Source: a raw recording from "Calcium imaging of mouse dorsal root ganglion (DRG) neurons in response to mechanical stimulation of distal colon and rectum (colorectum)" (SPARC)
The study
The authors image whole dorsal root ganglia (DRG, clusters of sensory neuron cell bodies) ex vivo, still connected to the mouse colorectum, to map which neurons respond to mechanical and chemical stimulation of the gut. VGLUT2-Cre mice crossed with Ai95D express GCaMP6f, which brightens when calcium rises.

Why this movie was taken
It is one of many recordings across ganglia, here L5 of a male, 26.4 weeks, zymosan group (treatment not explained in the record). The file name suggests graded colorectal distension, probably 15 to 60 mmHg; onset times are not recorded. "Lyr2" is not explained. Top: widefield fluorescence, reduced in size. Bottom: same field, aligned, each spot's rise over baseline relative to its surroundings (black none, white 5%), lightly smoothed. It hides field-wide changes; movement, focus shifts or debris can light it up, and rings or crescents are probably dust. 175 frames, one kept in 12 of 2100, span about 35 s (timed from this mouse's other recordings), so brief events can be missed. Scale unknown. Only a small share of a ganglion's neurons serve the colon.

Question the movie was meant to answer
Do any neurons in this ganglion change their calcium signal during the recording, and if so where and when?

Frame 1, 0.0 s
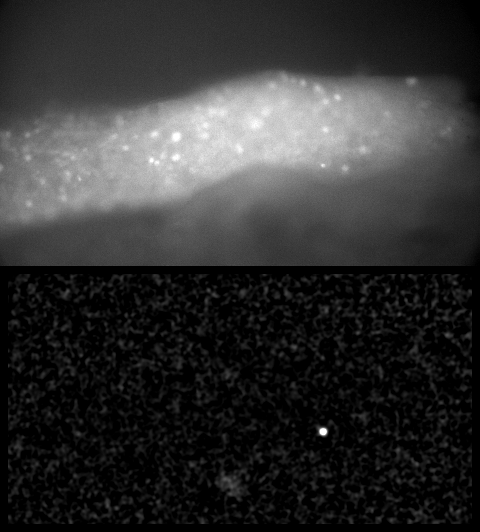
This L5 ganglion is a cluster of pseudounipolar sensory neurons. Each soma sits off a single axon whose peripheral branch reaches its target, for a small minority the colorectum, and whose central branch runs to the spinal cord. Normally, stretch of the gut wall opens mechanosensitive channels in afferent endings. Spikes travel to the ganglion and invade the soma, where voltage-gated channels admit calcium and GCaMP6f brightens. VGLUT2-Cre places the sensor in many glutamatergic afferents, so silence here would not mean the gut input is absent. Distension probably tests which somata respond and at what pressure; zymosan, often used elsewhere to inflame the colon, may have altered that sensitivity.

At the start most of the ganglion appears quiet. Scattered somata stand out against a hazy glow of out-of-focus cells and fibres, but their steady brightness may reflect sensor level, resting calcium or depth, and nearly all are dark in the relative-rise map. One exception is a small, sharp spot at the ganglion's margin, already above its own baseline. It could be a spontaneously firing neuron or one caught mid-response, but it is more compact than most neighbouring somata, so debris remains possible; its time course should help decide. A faint, diffuse patch lies outside the ganglion and is unlikely to be one of its neurons.

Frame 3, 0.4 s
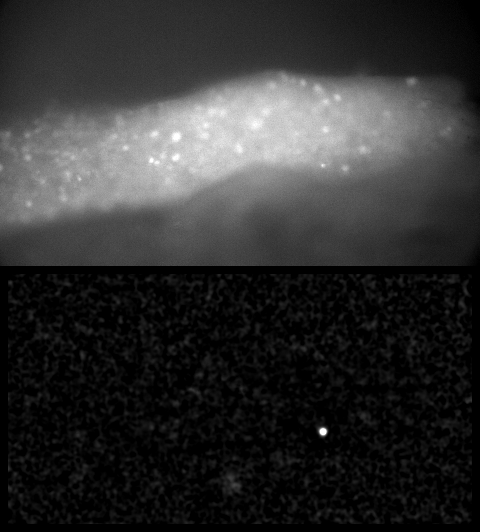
No additional neuron visibly joins in over this 0.4 s. The somata across the ganglion stay at their baselines, with only noise-level flicker in the relative-rise map, so there is no sign yet of a group of afferents being recruited by gut stretch.

The compact source at the ganglion's margin stays well above its own baseline without moving or spreading to neighbouring cells. If it is a neuron, its calcium is probably still raised by recent or continuing firing. In DRG somata, calcium is often cleared over seconds, as pumps and mitochondria remove what spikes let in, so persistence this short fits a slow decay as well as ongoing spiking. It fits stationary debris too. The map is saturated here and would hide a partial fall, so a gradual return to baseline, or a second rise, would be more telling. The diffuse patch outside the ganglion remains faint and gives no neuron-like response.

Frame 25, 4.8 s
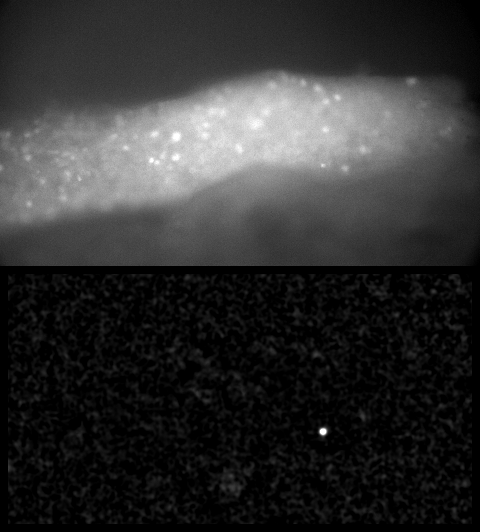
The ganglion remains at rest: over these 4.4 s no additional soma rises and holds above its baseline. Uninjured DRG somata generally fire little without input, so this may be a period before distension. If the gut is already stretched, its afferents here are either few or below threshold, or their spikes are too sparse to register.

The compact marginal source stays in place and no neighbour joins it. Its fluorescence holds steady to about 4.2 s, then slips by roughly a tenth of its excess by 4.8 s while the neighbouring soma does not, a dip that the saturated relative-rise map hides. GCaMP6f itself usually loses signal within about a second once calcium falls, so a rise lasting over 4 s would require calcium to stay high in a neuron, through continued firing or slow clearance after a large load. The late dip could be the first sign of firing slowing, but it is still too small to rule out a fixed bright particle. The diffuse patch outside the ganglion fades and returns between frames, more like slight tissue or focus movement than the fast-rise, slow-decay calcium signal of a spiking soma.

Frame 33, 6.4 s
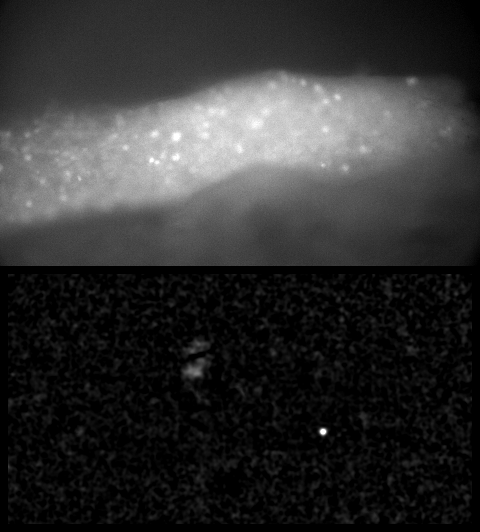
The small marginal source is now clearly losing fluorescence, as a neuron would if its firing slowed and its pumps began to remove calcium. The relative-rise map is still saturated there and hides it, but the source has lost about a third of its excess since roughly 4.4 s while the neighbouring soma holds steady. That makes a fixed bright particle less likely. The decline began before any visible shift of the tissue, so movement is a poor explanation.

The ganglion shows no convincing recruitment of other neurons. A new signal does appear, rising between 5.8 and 6.2 s and strengthening slightly by 6.4 s, but it is several soma-widths across and straddles the ganglion's margin, with part of it over the bath where there are no neurons. A firing DRG neuron should brighten as one rounded soma. A deep, blurred soma could spread its glow past the edge, but the dark band dividing this patch runs along the margin itself, which fits a slight shift of the tissue edge, or out-of-focus material passing over it, better than calcium entry. If gut distension tugged the attached nerve, it could cause such a shift, but nothing here shows that. The diffuse patch outside the ganglion has faded to background, again unlike a neuron.

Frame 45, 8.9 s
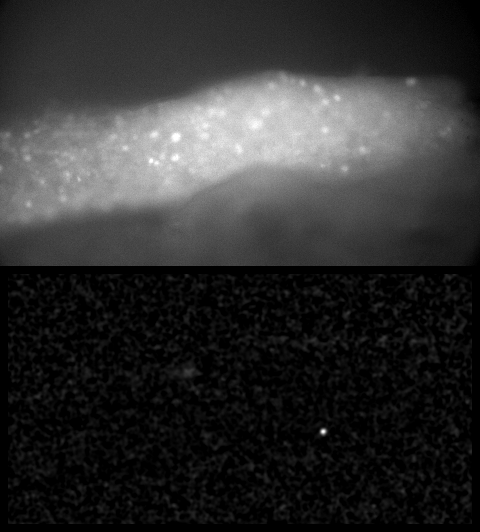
The compact source at the ganglion's margin keeps losing signal, as a neuron clearing calcium would. The fall that began near 4.4 s now brings it below the ceiling of the map at about 7 s. It is fastest up to 8.0 s, when little more than a third of the original excess remains, and then levels off to 8.9 s, while its spot in the fluorescence image fades and the neighbouring soma does not. That makes a fixed bright particle, which should hold steady, unlikely. In a neuron, the slow early decline would mean firing was tapering rather than stopping at once, and the pause near 8.9 s could be a few further spikes, with pumps and intracellular stores otherwise removing calcium faster than it enters. A small particle slipping slightly out of focus could still fade this way; a second rise at the same spot would favour a neuron.

No other soma convincingly joins in. The broad patch straddling the margin strengthens to about 7.2 s, its outer part shifting along the edge, then nearly disappears by 8.9 s. That migration supports tissue movement or passing material over calcium entry.

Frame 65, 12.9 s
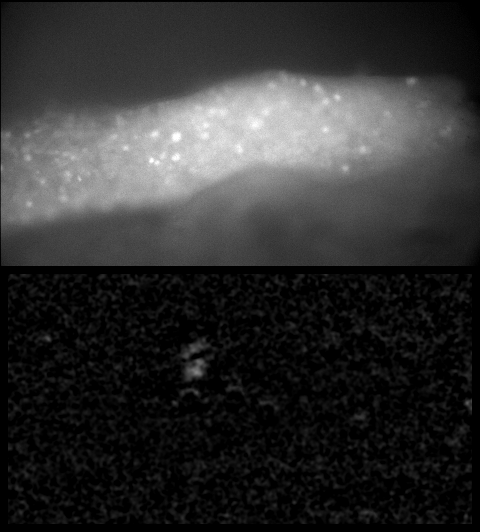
The compact source at the ganglion's margin completes its return to baseline, as expected of a neuron that has stopped firing and is clearing its calcium. It fades in place, is barely detectable at 11.5 s and is gone by 12.3 s, so the levelling-off noted at 8.9 s was only a slowing. The whole decline takes about 8 s, with a time constant near 4.5 s, far longer than GCaMP6f's own off-rate, so calcium clearance sets the pace, probably with dwindling spikes. In sensory neurons the plasma membrane calcium pump is the main exit route, and mitochondria help with larger loads (PMC3481352). No soma remains visible there, which fits a dim resting cell, or a small particle that drifted out of focus.

The broad patch straddling the margin returns by 12.9 s, again split along the edge, as thin arcs appear elsewhere and the tissue shifts. This ganglion shifts at a similar time in the mouse's other distension recording, so a pressure step in the gut may be pulling on the nerve, although no pressure trace confirms it. The arcs are dust seen against displaced tissue, and no soma is convincingly recruited. A faint glow over one soma inside the source's margin at this time is under one per cent and no higher than it was in the first seconds.

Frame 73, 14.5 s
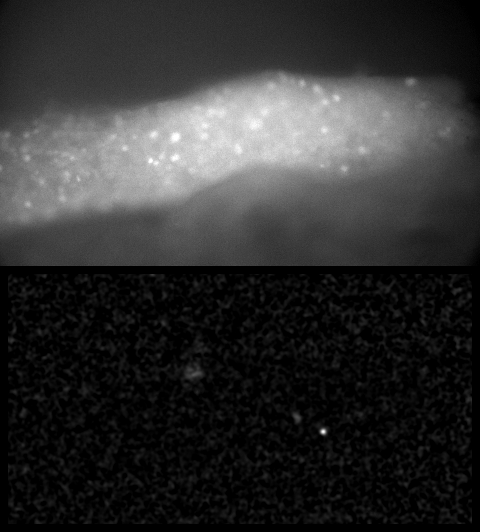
A small neuron probably fires again here: a compact source rises at the ganglion's margin, exactly where the earlier one faded. It is absent at 13.9 s, detectable at 14.3 s and near the top of the map by 14.5 s, when a small bright body also reappears in the fluorescence image beside a steady soma. That speed fits a burst of spikes opening voltage-gated calcium channels, with GCaMP6f following. Recurrence at the same point after full decay favours a neuron over a particle, although a particle moving back into focus remains possible. The rise comes over a second after the tissue shifted at 12.9 s. Gut stretch could therefore have driven it, but so could spontaneous firing, since the source was already high at 0 s.

A fainter patch rises with it, a few soma-widths into the ganglion, over a dim soma visible at rest. That soma may have fired a few spikes together with the marginal cell, although the signal is weak. No axon joins the two.

The thin arcs vanish by 13.7 s, before this rise, so the movement they marked is an unlikely cause. The broad patch fades after 13.9 s, without evidence of recruitment.

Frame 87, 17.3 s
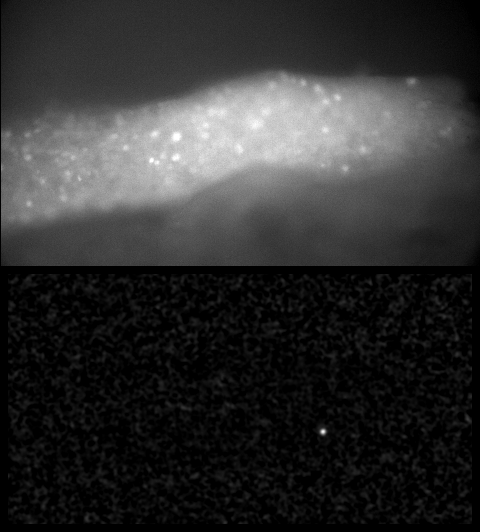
The small marginal neuron, if that is what it is, probably reaches its peak calcium and begins clearing it. Its compact signal keeps growing after 14.5 s, is strongest around 15.5 to 15.9 s, then shrinks and dims to 16.9 s, with little further loss by 17.3 s. A climb of over a second, longer than a single spike would usually give GCaMP6f, suggests a train of spikes adding calcium faster than pumps and mitochondria could remove it. The fall then means firing slowed or stopped. The slight hold at the end could be a few late spikes, or only noise. This second episode peaks and declines in place, at about two thirds of the initial height, while nearby somata stay dark in the map, which favours local calcium over tissue movement, though a particle shifting in focus remains possible.

The fainter signal over the dim soma deeper inside declines from 14.5 s and is lost by about 15.1 s, while the marginal source is still rising. A decay over roughly half a second suits a soma clearing the calcium of a few spikes, but its different course argues against its being part of the same cell. No other soma is recruited.

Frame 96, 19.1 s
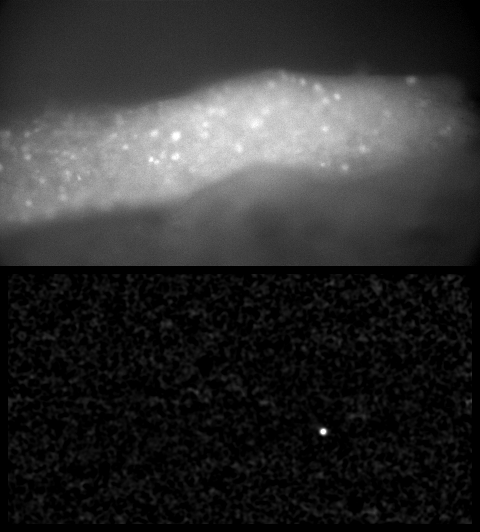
The small marginal neuron, if that is what it is, probably resumes firing before it has cleared the calcium from its second episode. Its signal dips a little further to 17.7 s, turns upward by 17.9 s, and climbs in place to saturate the map by 19.1 s, as its body also brightens beside the steadier neighbouring soma. The further dip makes late spikes a weaker explanation for the hold at 17.3 s. The rise takes over a second, which suggests repeated spikes adding calcium to what remained, faster than pumps and mitochondria remove it. Intermittent firing could be spontaneous or driven by sustained or repeated gut stretch, and the frames cannot say which.

The field shifts slightly over this interval, so a particle moving in focus is not excluded, but similarly sharp nearby somata stay near baseline, favouring a local calcium rise. No other soma is recruited, and a faint patch outside the ganglion at 18.5 s is gone by 18.9 s.

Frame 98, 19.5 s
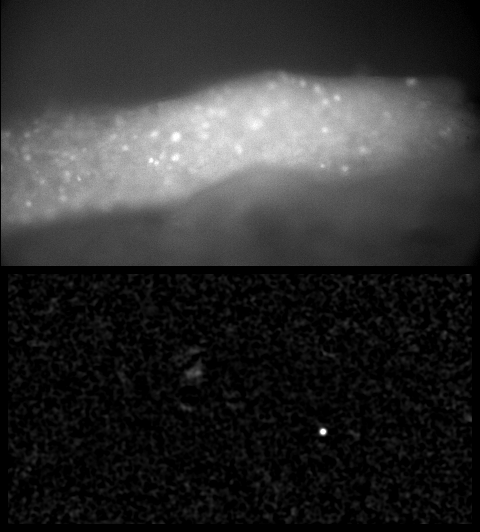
The small marginal neuron, if that is what it is, probably reaches the peak of its third calcium rise. The map is saturated from 19.1 s, but the source's own fluorescence still climbs to about 19.3 s and holds to 19.5 s, in place and without spreading, at about two thirds of its height in the first seconds. Over so short a hold this fits either continued spiking or a pause, because calcium clearance is slow enough to carry a recent load that long.

The ganglion shifts at 19.3 to 19.5 s. It does so at the same time in the mouse's other distension recording, but not in recordings with fluid flow along the lining, so a pressure step probably pulled on the nerve. The third rise began over a second earlier, so this step did not start it. A faint patch emerges with the shift just inside the opposite margin, where the split patches appeared before. Several deep somata recruited together could blur into such a glow. However, it is irregular, is split by dark bands and has no rounded soma shape, so movement or a focus change is likelier than calcium entry. No other neuron is convincingly recruited.

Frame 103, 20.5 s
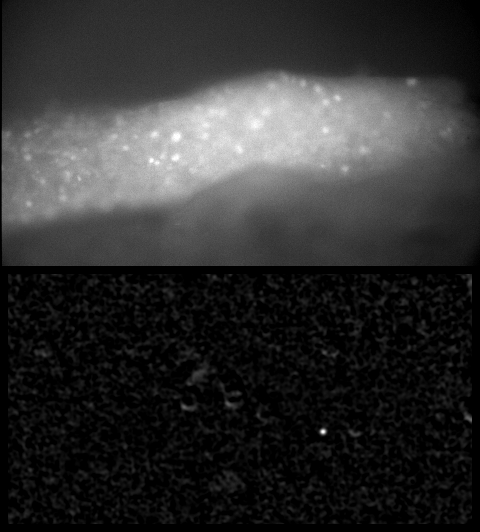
The small marginal neuron, if that is what it is, probably slows or stops firing and starts to clear calcium from its third load. Its signal holds near its maximum at 19.7 s, then shrinks and dims steadily in place to 20.5 s, still well above baseline, while its body fades beside a soma that stays bright. This places the third peak near 19.1 to 19.7 s, though saturation blurs the timing. Three rises at one spot, with neighbours near baseline, look more like intermittent bursting than focus drift, but the ganglion shifts again here, so focus is not excluded.

No other neuron is convincingly recruited. The patch inside the opposite margin lasts the full second but changes outline without resolving into a soma. The crescents that sharpen near it from 19.7 s do not match bright cell bodies and probably mark dust against the shifted tissue. With that shift still present, the patch's persistence does not yet argue for calcium entry.

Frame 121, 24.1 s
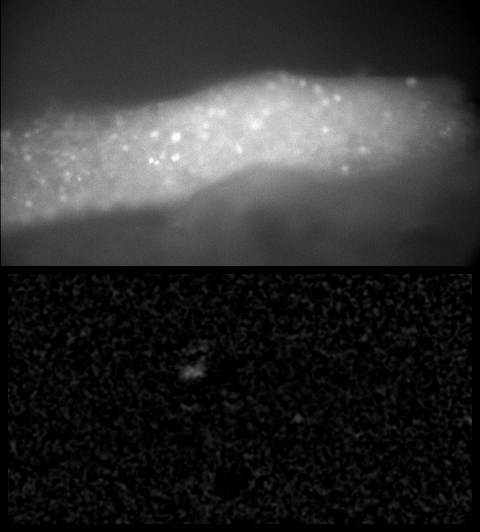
The small marginal neuron, if that is what it is, probably stops firing and clears its third calcium load. Its signal falls in place by 21.1 s, is faint at 21.7 s and has nearly merged with background by 22.3 s, with no rebound through 24.1 s, when its body is no longer distinct beside the steady neighbouring soma. This decline has a time constant near 2 s, against about 4.5 s for the first, which could mean less calcium to clear or fewer trailing spikes. The dust crescents persist to 23.9 s, so the tissue stayed displaced while this source faded, which makes movement a poor explanation.

The displacement lasted about 4.8 s and ends at 24.1 s, as it does in the mouse's other distension recording of this ganglion. Published work with this preparation used 5 s pressure steps (PMC6513768), so this was probably a distension step. The marginal cell lost calcium throughout it.

The dim soma deeper inside, where a weak signal rose at 14.5 s, brightens faintly again at 23.9 to 24.1 s. A few spikes could do this, but the tissue slips back at the same moment, so it is weak evidence. The patch inside the opposite margin also strengthens as the crescents fade, still irregular, which favours movement over calcium entry.

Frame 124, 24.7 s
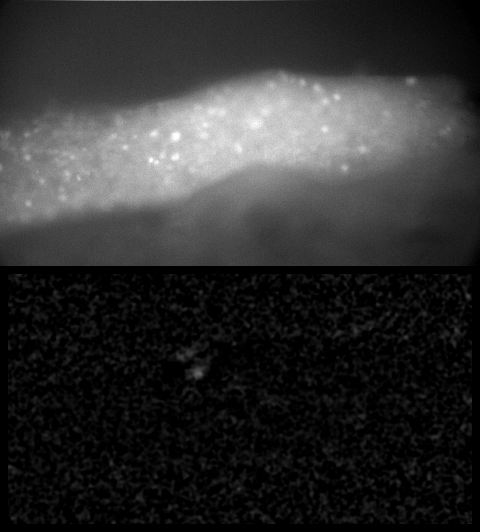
The ganglion shows no new neuronal firing over this 0.6 s. The small marginal neuron, if that is what it is, stays at baseline after its third episode, so any spikes it fires are too few to lift GCaMP6f visibly. The faint signal over the dim soma deeper inside drops at 24.3 s and is lost by 24.5 s, which would suit the calcium of a few spikes being cleared but is too weak to establish that.

The patch at the opposite margin persists but separates by 24.5 s into an inner part and an outer part that lies over the bath, with a dark band along the tissue edge between them. The inner part then becomes smaller and rounder at 24.7 s, as a soma might. However, it shifts slightly along the edge while the whole field moves, and the outer part cannot be a neuron. This split repeats the pattern at 6.4 and 12.9 s, so recurring edge movement, or material passing over it, remains likelier than calcium entry. Rhythmic gut motion could cause this, but that is a guess.

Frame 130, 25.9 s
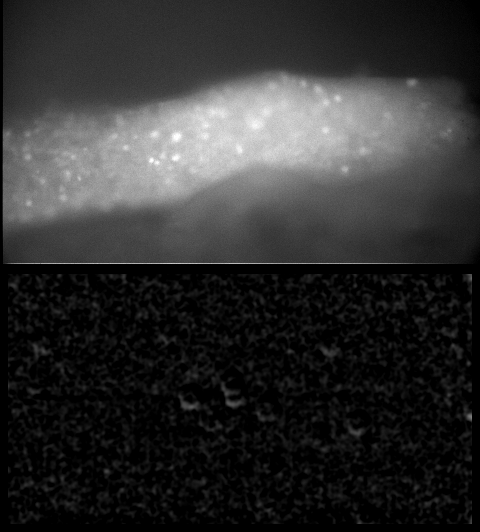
The ganglion is displaced, probably by a stronger distension step pulling on the attached nerve, but shows no convincing firing. Between 25.7 and 25.9 s the whole tissue shifts abruptly, further than at 19.3 s. It does so at the same moment in the mouse's other distension recording of this ganglion, and no such step appears in the recordings with fluid flow along the lining. Pressure itself was not recorded here, so this remains an inference. Several thin crescents appear together across the ganglion, mostly curved the same way and without matching cell bodies that brighten. Calcium entering a soma should fill a rounded body, and separate neurons need not share an orientation, so fixed dust seen against displaced tissue explains them better.

The patch at the opposite margin fades by 24.9 s and is lost in background by 25.1 s, before this jump. Its inner part is lost together with the outer part over the bath, so the brief rounding at 24.7 s was probably not a recruited soma. The small marginal neuron, if that is what it is, shows no fourth compact rise, although sparse spikes could still go undetected.

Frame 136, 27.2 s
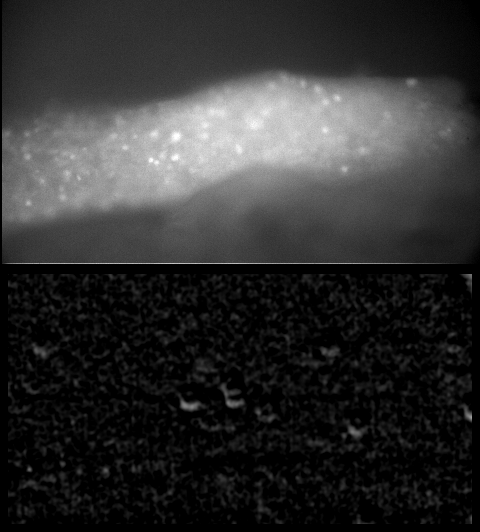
The ganglion stays displaced, and no neuron is convincingly recruited. The crescents hold their places and shared curvature from 25.9 to 27.2 s and sharpen slightly, so the shift is maintained rather than a brief twitch. That is what a held distension step would do by pulling on the nerve, and the mouse's other distension recording is displaced over the same period.

The small marginal neuron, if that is what it is, shows no strong fourth rise. That weakens focus change as the cause of its earlier signals, though this displacement may differ in depth. If this is a distension step, more than a second of it has not driven this cell visibly.

A faint patch just inside the margin appears at 26.1 s, peaks near 26.4 s and wavers without becoming a rounded soma, so edge movement is likelier than a deep cell's calcium. Several faint points near the opposite margin, one over a sharp soma, appear during the same displacement and are too weak to call firing.

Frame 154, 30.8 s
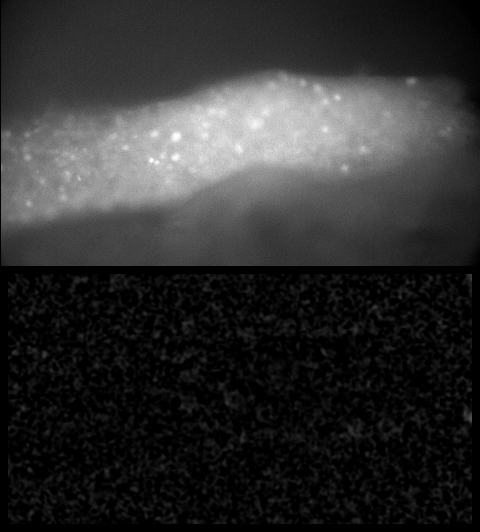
One soma in the ganglion probably fires weakly here. The dim cell a little inside the margin, at the place that brightened faintly with the marginal source at 14.5 s and again near 24 s, starts to rise at 27.4 s, with small peaks at 27.6 and 28.2 s, and is almost back by 29.0 s. A few spikes could load a neuron with this little calcium and let GCaMP6f fade within about a second. The crescents hold steady throughout, so movement is a poor explanation, and a third rise in the same soma-sized spot makes noise less likely. It begins about 1.5 s into the sustained displacement. If that is a distension step, gut stretch might have driven it, but the timing could be chance. The small marginal neuron, if that is what it is, shows no fourth episode.

The crescents persist to 30.6 s and vanish by 30.8 s without any soma changing, which confirms that they marked displacement rather than calcium. The displacement lasted about 4.8 s, like the one from 19.3 s, and the mouse's other distension recording ends its own at the same time. Two equal, abrupt holds fit valve-timed pressure steps, about 5 s long in published work with this preparation (PMC6513768), better than the gut's own contractions.

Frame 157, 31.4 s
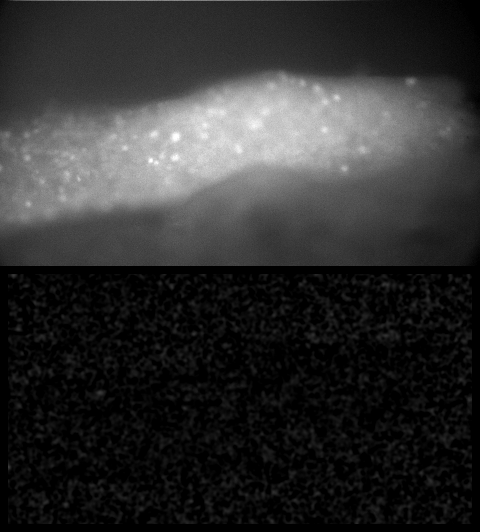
The ganglion stays at rest over this 0.6 s, with no soma rising and holding above its baseline. The small marginal neuron, if that is what it is, shows no fourth episode, about 9 s after its third faded. Any spikes it fires are probably too sparse to load visible calcium, whether its spontaneous bursting has paused or a gut input has ended.

A faint, streaky patch appears along the margin at 31.0 s, is much weaker by 31.2 s and is gone by 31.4 s. It spreads across the tissue edge instead of filling a rounded soma, so slight edge movement is likelier than calcium entry, as for the earlier split patches. A faint point inside the ganglion at 31.4 s barely exceeds the flicker and does not count as recruitment. The crescents do not return and the somata keep their steady brightness, so the end of the displacement brought no delayed neuronal response so far.

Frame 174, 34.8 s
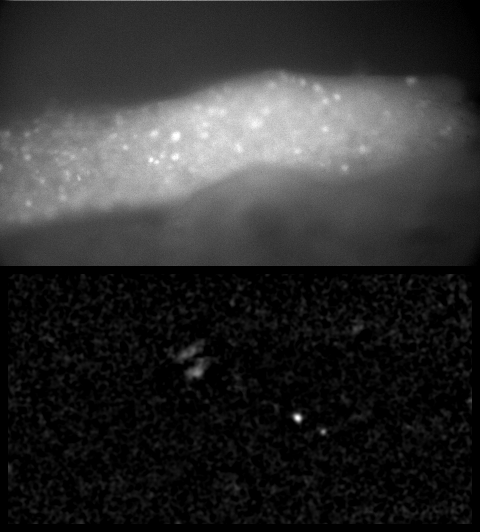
The ganglion now has a convincing active neuron. The dim soma just inside the margin that brightened weakly near 14.5, 24 and 28 s probably fires two short bursts. Its signal appears at 33.0 s, peaks near 33.4 s, is close to rest at 34.0 to 34.2 s and is strong again at 34.8 s, when a rounded body stands out in the fluorescence image where it was barely distinct at 31.4 s. The fluorescence gains nearly a tenth within about 0.4 s and loses it within about 0.6 s, which fits a few spikes briefly opening calcium channels, with small loads cleared quickly. The first burst starts over 2 s after the displacement ended. The same soma also flashes in the mouse's fluid-flow recordings but not in its other distension one, so this firing is probably not tied to gut stretch.

The small marginal neuron, if that is what it is, reactivates weakly. A dimmer point emerges at 34.2 s exactly where its earlier episodes were, and reaches about a quarter of its height at 0 s by 34.8 s. It is therefore a different cell from the soma that burst first. Shared input could explain their overlap, but that is a guess.

The split patch straddling the opposite margin returns by 34.8 s, suggesting tissue movement. It was absent during the first burst, so movement explains that rise poorly.

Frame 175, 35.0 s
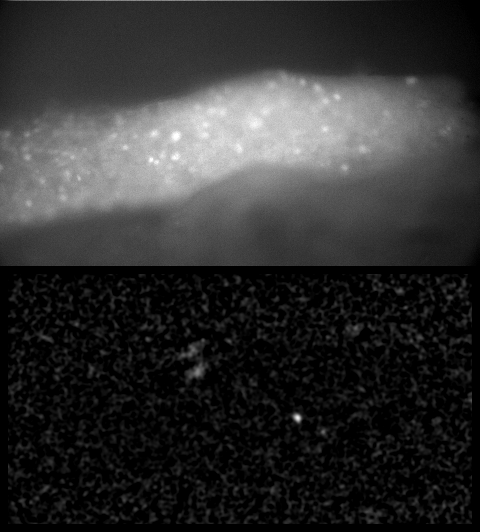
The active soma just inside the margin is probably starting to clear calcium from its second burst. Its signal stays in place and far above baseline but is slightly smaller and dimmer than at 34.8 s, and its body stands out less from the surrounding tissue. Falling this soon would fit a brief burst that has ended, with pumps and GCaMP6f's off-rate taking over. Only the possible start of the decay is caught, not its course.

The small marginal neuron, if that is what it is, dims by about a third but remains above its resting level, so its weak reactivation probably also involved only a few spikes. Flicker rises across the map and the split patch at the opposite margin also weakens slightly, so one small step down in each signal is weak evidence.

No other soma is recruited. Visible activity in this recording was confined to two sources near one margin, one clearly soma-sized and one smaller. Both were active outside the displacements that probably mark distension, so neither can be assigned to gut stretch.

